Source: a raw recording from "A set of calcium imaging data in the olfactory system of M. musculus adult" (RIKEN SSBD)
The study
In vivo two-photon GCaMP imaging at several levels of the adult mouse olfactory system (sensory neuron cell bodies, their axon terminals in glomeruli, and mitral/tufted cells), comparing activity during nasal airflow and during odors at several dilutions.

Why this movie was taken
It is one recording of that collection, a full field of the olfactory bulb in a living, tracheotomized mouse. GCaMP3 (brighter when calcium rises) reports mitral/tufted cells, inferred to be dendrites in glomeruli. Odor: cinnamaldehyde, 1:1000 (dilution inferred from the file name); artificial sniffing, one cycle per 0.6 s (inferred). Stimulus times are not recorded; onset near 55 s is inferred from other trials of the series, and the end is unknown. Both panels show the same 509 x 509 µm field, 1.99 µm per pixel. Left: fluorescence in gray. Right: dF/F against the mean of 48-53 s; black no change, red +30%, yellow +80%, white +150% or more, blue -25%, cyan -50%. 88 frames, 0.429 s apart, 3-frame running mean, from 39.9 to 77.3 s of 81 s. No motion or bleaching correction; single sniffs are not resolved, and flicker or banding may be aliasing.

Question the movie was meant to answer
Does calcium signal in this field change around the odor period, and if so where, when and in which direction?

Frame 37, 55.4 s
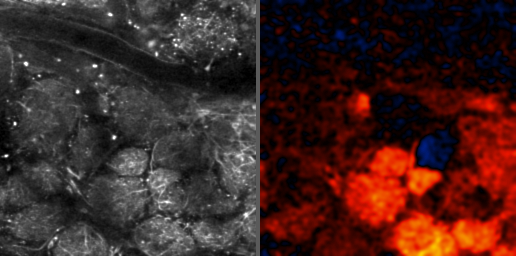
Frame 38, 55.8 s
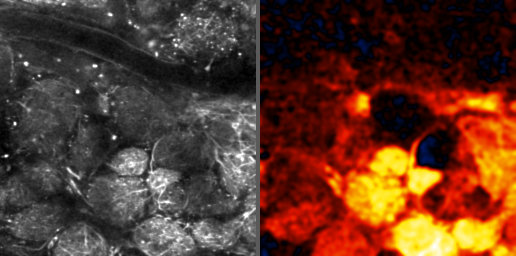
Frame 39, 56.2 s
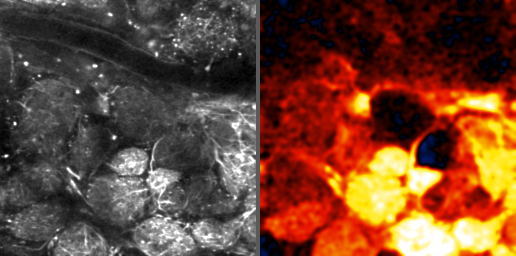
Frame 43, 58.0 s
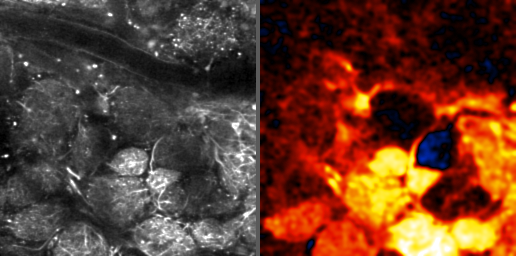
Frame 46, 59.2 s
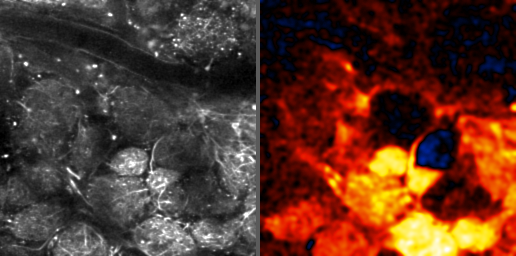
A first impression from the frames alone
One tuft is suppressed during the odor but keeps much of its sniff rhythm. Seen: this tuft falls 5-10% at 55.4 s, nearly recovers around 56 s, then stays about 6-9% low inside a sharp border until 69.6-70.0 s, while the tufts touching it gain tens of percent. The notes measure about two thirds of its pre-odor sniff rhythm surviving, and the same suppression in a repeat trial. Inference: its mean drive falls while its sniff-locked drive largely remains. That fits a tonic subtraction (interglomerular inhibition) or partial antagonism at the receptor better than loss of airflow. Haze from excited neighbours probably hides part of the depth: its right side was near baseline only while the neighbours were brightest.

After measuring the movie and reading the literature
One glomerulus dims during odor, sniff rhythm weaker
In both of 2 trials in one mouse, one glomerulus dims by about 7-9% while cinnamaldehyde brightens most of its neighbours, and its sniff rhythm continues at an estimated 57-65% of its earlier size, which looks like a known kind of odor inhibition.

First, what could not be tested: no airflow-only trial, second odor, sensory-terminal recording, drug or unaveraged frames were available. The cause of the dimming is untested, and everything rests on one glomerulus in two trials of one field.

The dimming itself is confirmed in 2 of 2 trials. While most of the lower field brightens, one glomerulus, about 70 um across, falls by 9.2% and 7.4%. A scan of 1444 patches not chosen for the effect finds drops beyond 3% only there, in both trials. Smaller pixel blobs near the vessel and right edge also go negative, to -9.4%, so it is the only patch-sized drop, not the only negative region. Motion is too small and the border too sharp for drift or focus. Signal recovers about two seconds after the neighbours fall, in both trials. The early dip and near-recovery is seen in one trial only; the other starts with a rise.

The right half is not below baseline during odor but drops well below as neighbours switch off, as expected if haze masks suppression there.

The rhythm falls to 57% (95% CI 33-83) and 65% (46-93) and recovers. A uniform haze term lowers this to 37% and 48%. The right half shows no clear loss (78% and 84%, intervals including 100%). So the rhythm survives in part, but how much belongs to this glomerulus is uncertain. Its phase is not distinguishable from the oval neighbour's.

Could processing have made this? The 3-frame mean weakens sniffs about fivefold, equally in all periods if pacing is fixed; a known sinusoid is recovered to within about 13% in every window. A frequency change of 0.0085 Hz would alter the gain by about 8%, too little for the loss seen, though odor-window frequency is poorly fixed by the tuft alone. The undersampled scan gives alias, not true sniff, shape. The detector offset and display floor change the percentage of the dip, not its sign. The excerpt ends at 77.3 s, so late recovery is unseen.

The reader's tonic subtraction is not supported, since amplitude falls as well; gain reduction or a nonlinear indicator fit as well. Bulbar inhibition is my preferred inference (about 60%), receptor inhibition the main rival (about 30%).

Suppressed mitral/tufted glomeruli beside excited ones are known (PMC11908152), as is suppression of ongoing activity in cells (PMC6597857) and sniff-locking without odor (PMC7378796). The likely source, Iwata et al. 2017, could not be opened. What remains new is small: mean and rhythm read together in one suppressed glomerulus.

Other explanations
Receptor-level inhibition (inverse agonism, antagonism of basal or mechanosensory drive): about 30%. For: inhibitory responses are reported in sensory-neuron glomeruli (PMC7335155); lowers mean and rhythm together. Untested here.
Haze supplying the surviving rhythm: partial contribution likely, whole explanation about 15%. For: uniform-haze fit keeps only 37-48%; the right side, most exposed to haze, keeps more (78-84%); a weakly responding glomerulus nearby gained rhythm during odor (1.53 to 1.91 and 1.90 to 2.38, ratio CI includes 1); tuft phase is not separable from the oval's phase. Against: surviving rhythm scales with the pre-odor map. The quiet glomerulus above shows no rise, but it is a weak control because its haze is small (+2.8%).
Loss of airflow: <2% as sole cause; rhythm persists at the alias frequency in the tuft, and in oval, triangle and bottom glomeruli grows 3.2-7.5 fold.
Motion or focus: about 2%.
Sniff-frequency change altering the running-mean gain: small if pacing is fixed; 0.0085 Hz changes gain by about 8% (0.187 to 0.172). Odor-window frequency alone is poorly constrained, so not excluded from tuft data alone.
Pure subtraction with a nonlinear indicator: not excluded.
Bleaching: rejected, signal returns to or above baseline.

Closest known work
Nearest: PMC11908152 (passages opened): two-photon mitral/tufted glomeruli in awake mice; glomeruli suppressed by odor occur in fields with excited ones, and suppression correlates with excitation. Same: suppressed beside excited glomeruli. Differs: awake, dilution series; no passage I read measures a sniff rhythm inside a suppressed glomerulus. It cites Economo et al. 2016 (not opened).
PMC6597857 (passages opened): artificial inhalation, single mitral/tufted cells; suppression visible only when ongoing activity is high. Differs: cells, GCaMP6f, inhalation-triggered averages.
PMC7378796 (passages opened): sensory and output neurons lock to sniffing without odor. Differs: not about suppressed glomeruli.
PMC7335155 (passages opened): antagonism in sensory neurons; inhibitory responses easier to detect in glomeruli than somata. Differs: sensory neurons, mixtures. Cites Inagaki et al. 2020 (not opened).
Left as new: only a joint reading of mean and sniff amplitude in one suppressed glomerulus, with wide error bars.

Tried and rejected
Corrected from my first version: neighbours' rhythm growth is 3.2-7.5 fold in oval, triangle and bottom glomeruli (not 2-6), but only 1.5-2.2 in two others and 0.88 in the left one. The contrast between a fixed tuft phase and shifting neighbours is withdrawn. 'Silent glomerulus gained no rhythm' is demoted to a weak control. 'Airflow loss excluded' is narrowed to 'as sole cause'.
Against my reading: right half shows no clear rhythm loss; odor-window frequency is poorly constrained (0.600-0.730 and 0.620-0.724 Hz); off-frequency background is higher after odor.
Failed models: step-plus-neighbour haze fit gave negative haze (-0.039, -0.024) and blurred-neighbour term was unstable (+0.10, -0.27). Early dip with near-recovery: 1 of 2 trials and only half a recovery.

